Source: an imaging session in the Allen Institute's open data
# Flash cells and gap cells: deep visual cortex takes turns with a familiar picture

When a well-known picture flashes in front of a mouse, one expects the excitatory neurons of its visual cortex to fire during the flash. In this patch of deep primary visual cortex, 40% of the activity began in the longer blank gaps between flashes. The neurons took turns. One group answered the picture within about a tenth of a second, most of its members to a single picture only. A second group, mixed in among the first, was nearly silent during the picture and fired in the gap that followed.

The first group held a surprise of its own. Its responses varied greatly from flash to flash, and small shifts of the eye predicted that variation better than running or pupil size did. All the measurements here come from one session in one mouse.

## The circuit and the experiment

Primary visual cortex receives the eye's signals through the thalamus, most densely in layer 4. Layer 5, just beneath, combines input from across the cortical column and sends much of its output to the rest of the brain. This recording was made 375 micrometres down, probably in upper layer 5. In an earlier Allen Institute survey, layer 5 cells were imaged at 365 to 435 micrometres and layer 4 cells just above that (Esfahany and colleagues, 2018, eNeuro). Here excitatory neurons of all layers carried the calcium indicator GCaMP6f, so depth is the only evidence for layer.

A two-photon microscope followed 150 distinct neurons at 31 frames per second. Their activity appears as transients: brief rises in fluorescence, measured relative to resting brightness (ΔF/F). A transient probably marks a burst of spikes, and single spikes will often have been missed.

The mouse, a 19-week-old female, ran freely on a disc with its head fixed. One of eight natural pictures flashed for 250 ms, followed by 500 ms of grey, over and over. When the picture changed, a lick within 750 ms earned water. The hour held 256 changes and 186 flashes that were unexpectedly omitted. Five minutes of plain grey came before and after, and a short film, shown ten times, closed the session. The pictures were thoroughly familiar from 17 earlier sessions.

## 1. Two groups of neurons divide each cycle between them

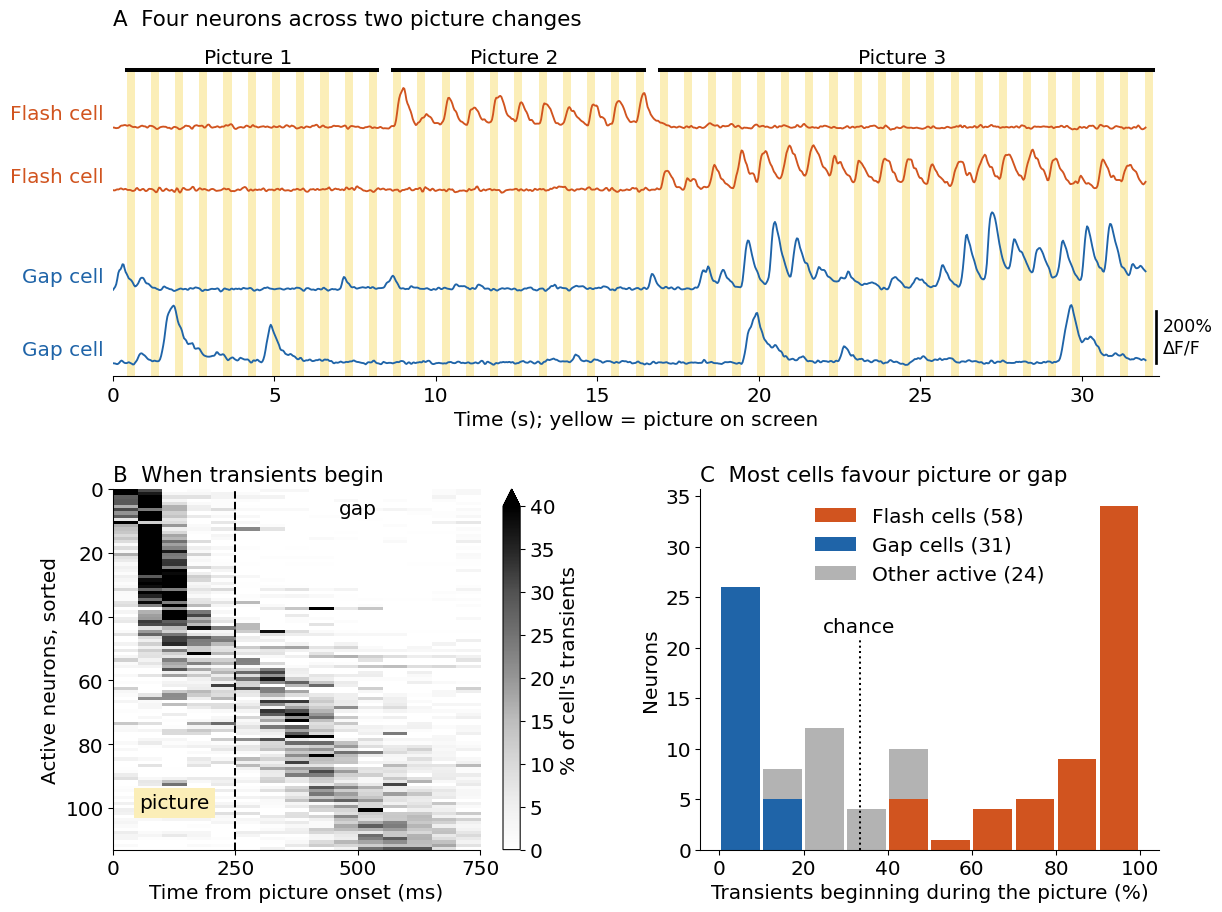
Of the 150 neurons, 113 gave at least 30 transients during the task. A cell indifferent to the stimulus would start a third of them during the picture. Instead most cells lay near one extreme or the other (panel C). The 58 flash cells started a median of 92% of their transients during the picture, typically 100 ms after it appeared. The 31 gap cells started only 6% then. Their typical onsets formed a continuum, from 110 to 340 ms after the picture vanished. The other 24 active cells had no firm allegiance.

Timing was a stable trait of each neuron, agreeing between separate halves of the trials with a correlation of 0.95. Scrambled timing produced, on average, less than one cell of each kind. Gap cells kept their timing whether the mouse ran, licked or rested. They also kept it with or without correction for the glow of the surrounding axons and dendrites, called the neuropil.

The groups differed beyond their timing. On a steady grey screen the median gap cell gave 1.8 transients per minute, and the median flash cell only 0.1. Gap-cell transients also lasted longer, 0.32 s against 0.26 s at half height, a difference due to the later-firing cells. It remained among transients of similar size, and outside the task. Yet the two groups had cell bodies of similar size and showed no detectable clustering.

One guess is that flash cells are dominated by fast input from the thalamus and layer 4, while the later gap cells are more excitable layer 5 neurons that fire longer bursts. The recording cannot establish that these are different cell types.

## 2. A handful of cells is enough to name the picture

A repeated flash activated about four of the 150 neurons. The number ran from 1.6 for the least effective picture to 7.4 for the most effective. The median neuron gave 1.4 transients per minute, and the 15 most active produced 58% of the summed signal. A typical transient raised fluorescence by about half, while the largest 1% exceeded 500%.

Flash cells were highly selective. For 45 of the 58, no second picture was even half as effective as the best one. The median cell answered just 24% of flashes of its best picture, but nine cells answered more than 80%, and one answered 99%. Together the flash cells identified the picture on 93% of single held-out flashes, where chance is 12.5%.

Many quiet cells were capable of more. The 37 neurons that barely fired during the task rose from an average of 0.2 to 1.4 transients per minute during the film, though about half stayed quiet. Only four of the 15 busiest cells in the task were among the 15 busiest in the film.

Sparseness here probably reflects cells that need a close match to their preferred pattern before they burst, and eight pictures offer few matches. Familiarity may add to it: in upper layers, excitatory cells are more selective for familiar pictures than for new ones (Garrett and colleagues, 2020, eLife).

## 3. Early gap cells answer the picture's end, and late ones recover from suppression

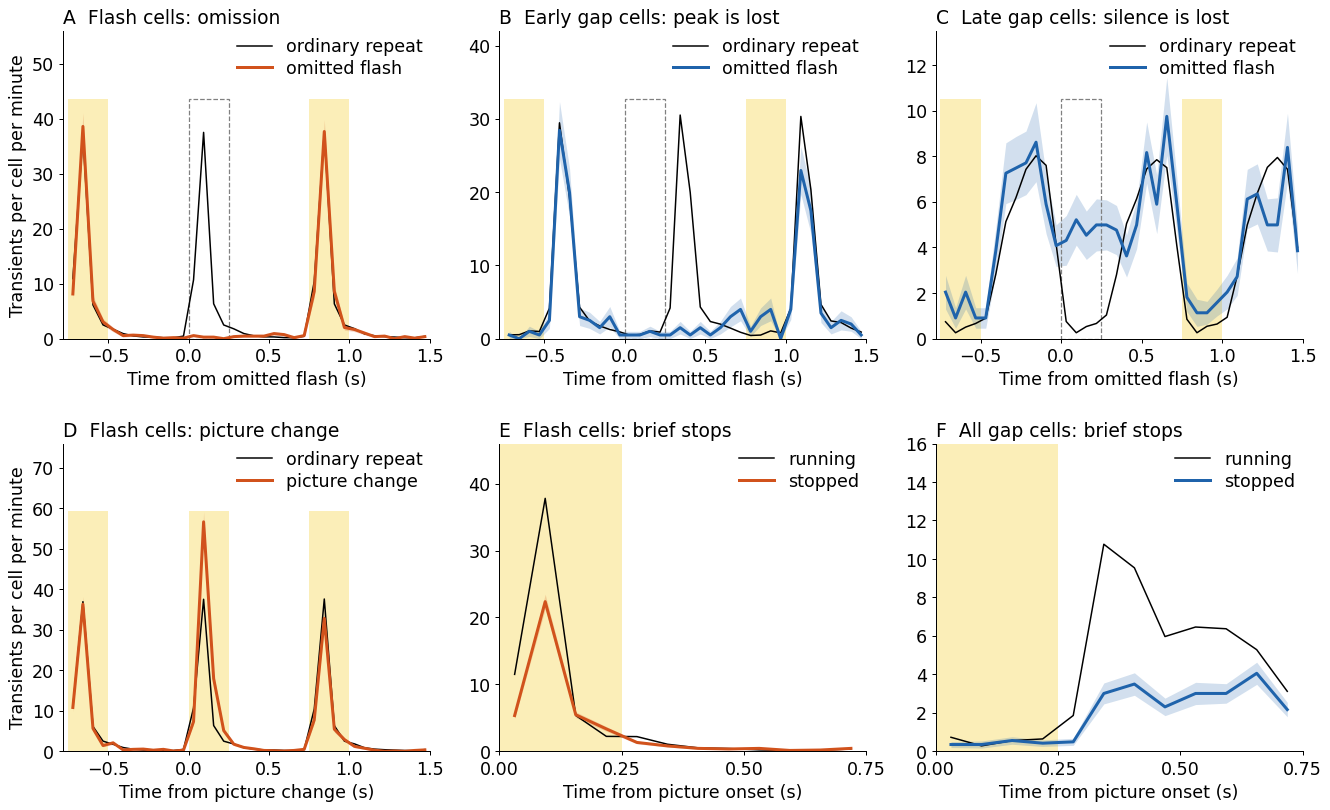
Near the end of the task, with the mouse running, gap cells gave 0.7 transients per minute during pictures and 8.8 in the gaps. On the steady grey screen just afterwards they gave 4.0. Omitted flashes show that this average mixes two behaviours (panels A to C; yellow marks pictures).

The earliest third of the gap cells, firing within about 180 ms of the picture's end, needed a picture to disappear. They gave 8.0 transients per minute in an ordinary gap but only 1.7 after an omission, and stayed quiet in the empty slot itself. Two cells supplied 70% of these transients, but all fired more in the gaps than on the final grey screen.

The later two-thirds were instead held down by the picture. They gave 0.5 transients per minute while it was on and 4.9 when it was omitted. As a group they showed no clear rebound, firing no more after a real picture (5.3) than after a missing one (6.0). They kept going through the prolonged blank, and no neuron showed a reliable burst at the moment the picture was due. Electrical recordings in this task likewise found picture-suppressed cells and ramps in visual cortex rather than timed omission responses (Nitzan and Buzsáki, 2025, Science Advances).

Activity in the gap carried information. In 29 of the 31 gap cells its strength depended on which picture had just gone. The best picture accounted for about 60% of an early cell's response across the eight pictures and 33% of a late cell's, against 81% for a flash cell. Because these are new transients, the selectivity is not leftover fluorescence from the flash.

This echo faded quickly. Gap cells identified the preceding picture 41% of the time in the first half of the gap and 21% in the second half. During an omission they managed 15%, close to chance. The whole population kept a faint trace, 24%, by one test but not by another. Gap cells therefore look like a poor store for the picture that the mouse must remember.

The early cells probably respond to the picture's disappearance as a new change in contrast. The late cells are probably silenced by local inhibition, which some pictures recruit more than others, and resume firing as it lifts. Delayed, stimulus-selective firing after a flash is also known from upper layers (Funayama and colleagues, 2015, PLoS Biology), so it need not be special to this depth.

## 4. Most adaptation takes a single flash

A changed picture activated 6.1 neurons on average, against 3.6 for the flash before it. By its second showing the number was back to 3.6 (panel D above shows the flash cells), partly because the mouse had often stopped to lick. When it kept running, the first three showings activated 6.5, 4.9 and 4.3 cells, and later ones 4.1. Further repetition did little. In long runs of one picture, strong responses fell by only 9% between the first few repeats and the twenties.

The change mainly brought in occasional responders. Cells that reliably followed a picture went from answering 73% of repeats to 81% of first showings. Cells that seldom answered it went from 9% to 27%. The underlying response grew about 1.4-fold in the first set and 1.7- to 3-fold in the second, depending on the measure. A general boost, acting on cells near their threshold, could explain part of the recruitment. The neuropil response grew about fourfold, which hints at a larger change signal in fibres and in cells too weakly active to detect singly.

An omission, which lengthens the blank from 0.5 to 1.25 s, gave only partial recovery. The next response was 10 to 35% larger, depending on the measure, compared with 45 to 130% for a changed picture.

This pattern fits synapses that weaken quickly with use and take more than a second to recover. A different picture would arrive through rested synapses and so evoke more activity. Hu and colleagues (2021, PLoS Computational Biology) proposed such depression as the memory behind this task. The fast fading of the gap-cell echo is consistent with their view, though no synapse was measured here.

## 5. Part of the apparent noise follows the eye

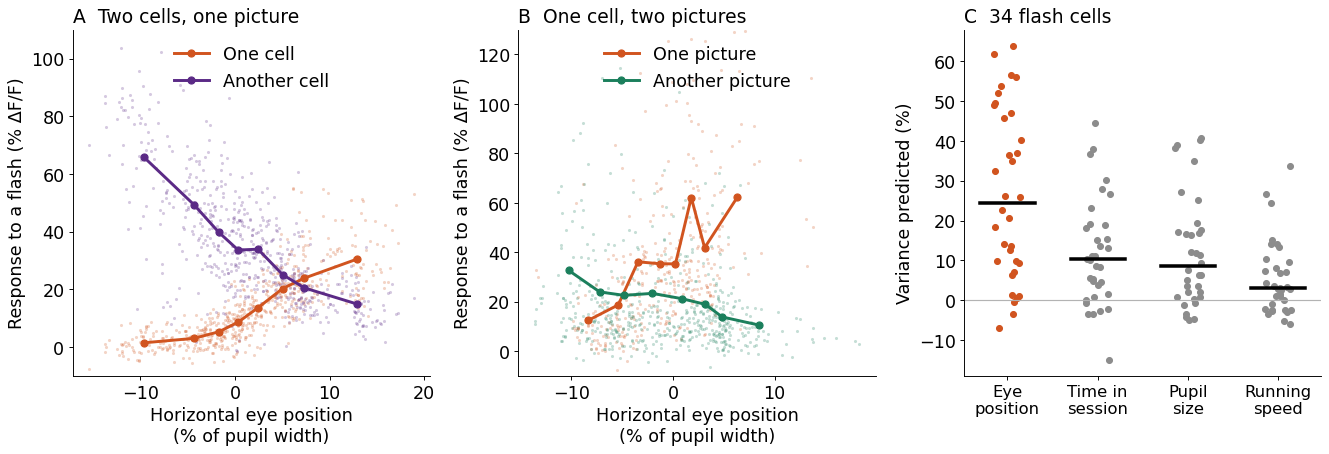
The mouse's eye wandered sideways over a small range, spanning about a sixth of the pupil's width for most of the task. Among the 34 flash cells that answered at least a fifth of the flashes of their best picture, eye position predicted a median of 24% of the flash-to-flash variance on held-out trials, and up to 64%. Elapsed time predicted 10%, pupil size 9% and running speed 3%, leaving aside one long rest. In the first 40 minutes, when the eye strayed less, its share was only about 9%. With the eye toward a cell's less favoured side, its response was typically 40% of that on the favoured side.

The dependence held in 25 of the 34 cells after allowing for running, pupil size, elapsed time and brain movement, beyond which the eye explained about 10% of the variance. Eighteen preferred one direction and seven the other. Cells tuned to the same picture could pull in opposite directions (panel A), which a general rise in arousal would not easily produce. At least two cells reversed their preferred direction between pictures (one is in panel B), which a shift in microscope focus cannot explain.

Eye position also shaped how neurons varied together. Pairs that shared a picture and a preferred eye direction had a median response correlation of +0.63. The few pairs that shared a picture but preferred opposite directions had a correlation of −0.33. With eye position accounted for, both became modestly positive, +0.29 and +0.18. What looked like competition between neurons came from their different dependence on gaze.

The probable mechanism is simple. Each neuron sees a small part of the scene, and a slight turn of the eye slides an edge into or out of that region. If so, these cells signal a local feature at a particular place on the retina, even after long familiarity with the picture.

## 6. Both groups weaken when the mouse stops

The mouse often halted briefly, typically for 0.7 s, with its pupil almost unchanged. When it was still during a picture, flash cells gave 35% fewer transients than during running. When it was still during a gap, gap cells gave 57% fewer (panels E and F of the second figure). Both losses remained at matched eye positions. About nine in ten of these moments involved licking, so stopping and licking are hard to separate. But during one six-minute rest, when the pupil narrowed by 17% and the eye shifted, both groups also lost about 40% of their activity. Running is well known to amplify visual responses, and here it seems to lift both halves of the cycle.

Over the hour the circuit showed no overall fatigue. Between the first and last quarter-hours, at the same running speed, flash-cell activity rose by 30% and gap-cell activity by 50%, mostly in the late cells. The eye had drifted too. At matched eye positions the flash-cell rise shrank to an unreliable 11%, whereas the gap-cell rise remained at 47%.

The growth outlasted the pictures. Gap cells averaged 1.4 transients per minute on the grey screen before the task and 3.9 on the one after it. Flash cells rose about fourfold from a much lower start. Rising arousal could be responsible, since the pupil widened by 16% over the hour. However, resting fluorescence rose by about 8%, and the gap cells that brightened most tended to gain most, so a slow change in focus may contribute. This result is weaker evidence than the others and should not be read as learning.

## 7. The cortex signalled changes that the mouse was too slow to report

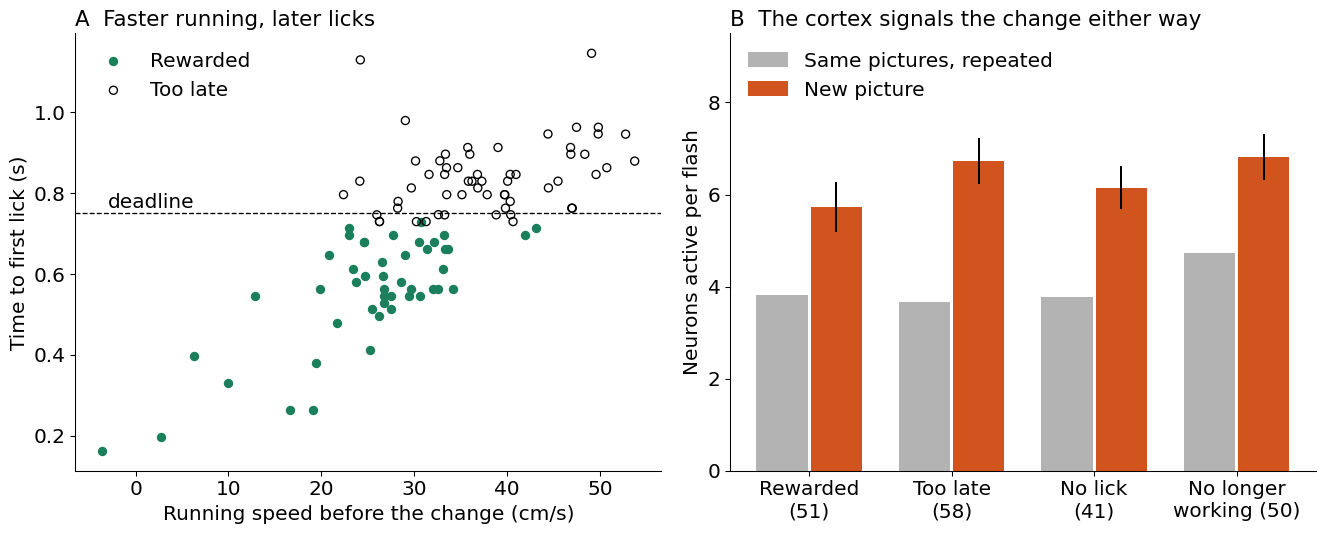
On paper the mouse performed badly, earning water on 60 of 256 changes. It largely stopped working after 40 minutes. But even before then, many of its misses were failures of timing. Of 101 misses in that period, 58 were followed by a lick at or just after the deadline. The mouse licked within a second of 68% of changes, against 16% of comparable repeats.

It generally brought the disc to a halt before licking. The faster it was running, the later the lick came (rank correlation 0.70; panel A). From much above 35 cm/s it rarely made the deadline.

The neurons registered the change whatever followed (panel B). A change activated 5.7 cells before a rewarded lick, 6.7 before a late lick and 6.1 when no lick came. After the mouse had stopped working but was still running, a change activated 6.8. The slightly lower figure on rewarded trials fits the slower running on those trials. Nor were the pictures that drove this patch hardest the ones the mouse reported best. Its response rate ranged from 25% to 100% across the eight pictures, with no relation to the number of cells recruited.

The change signal in this patch thus behaves as a sensory signal, present with or without a decision. Whether it earned water probably depended on circuits downstream, and on the time needed to brake.

## What this adds up to

This deep patch of cortex answers a familiar picture in sequence. First comes a sparse, sharply tuned response that depends on where the eye points and is strengthened by change. A few other neurons then mark the picture's disappearance, and a larger set, silenced while it was present, resumes firing. Their echo of the picture largely fades within half a second, and both halves of the cycle weaken when the mouse stops. An average across all the cells would blur these patterns together. The main open question is whether flash cells and gap cells send their axons to different places, so that different parts of the brain hear about a picture's arrival and its departure.

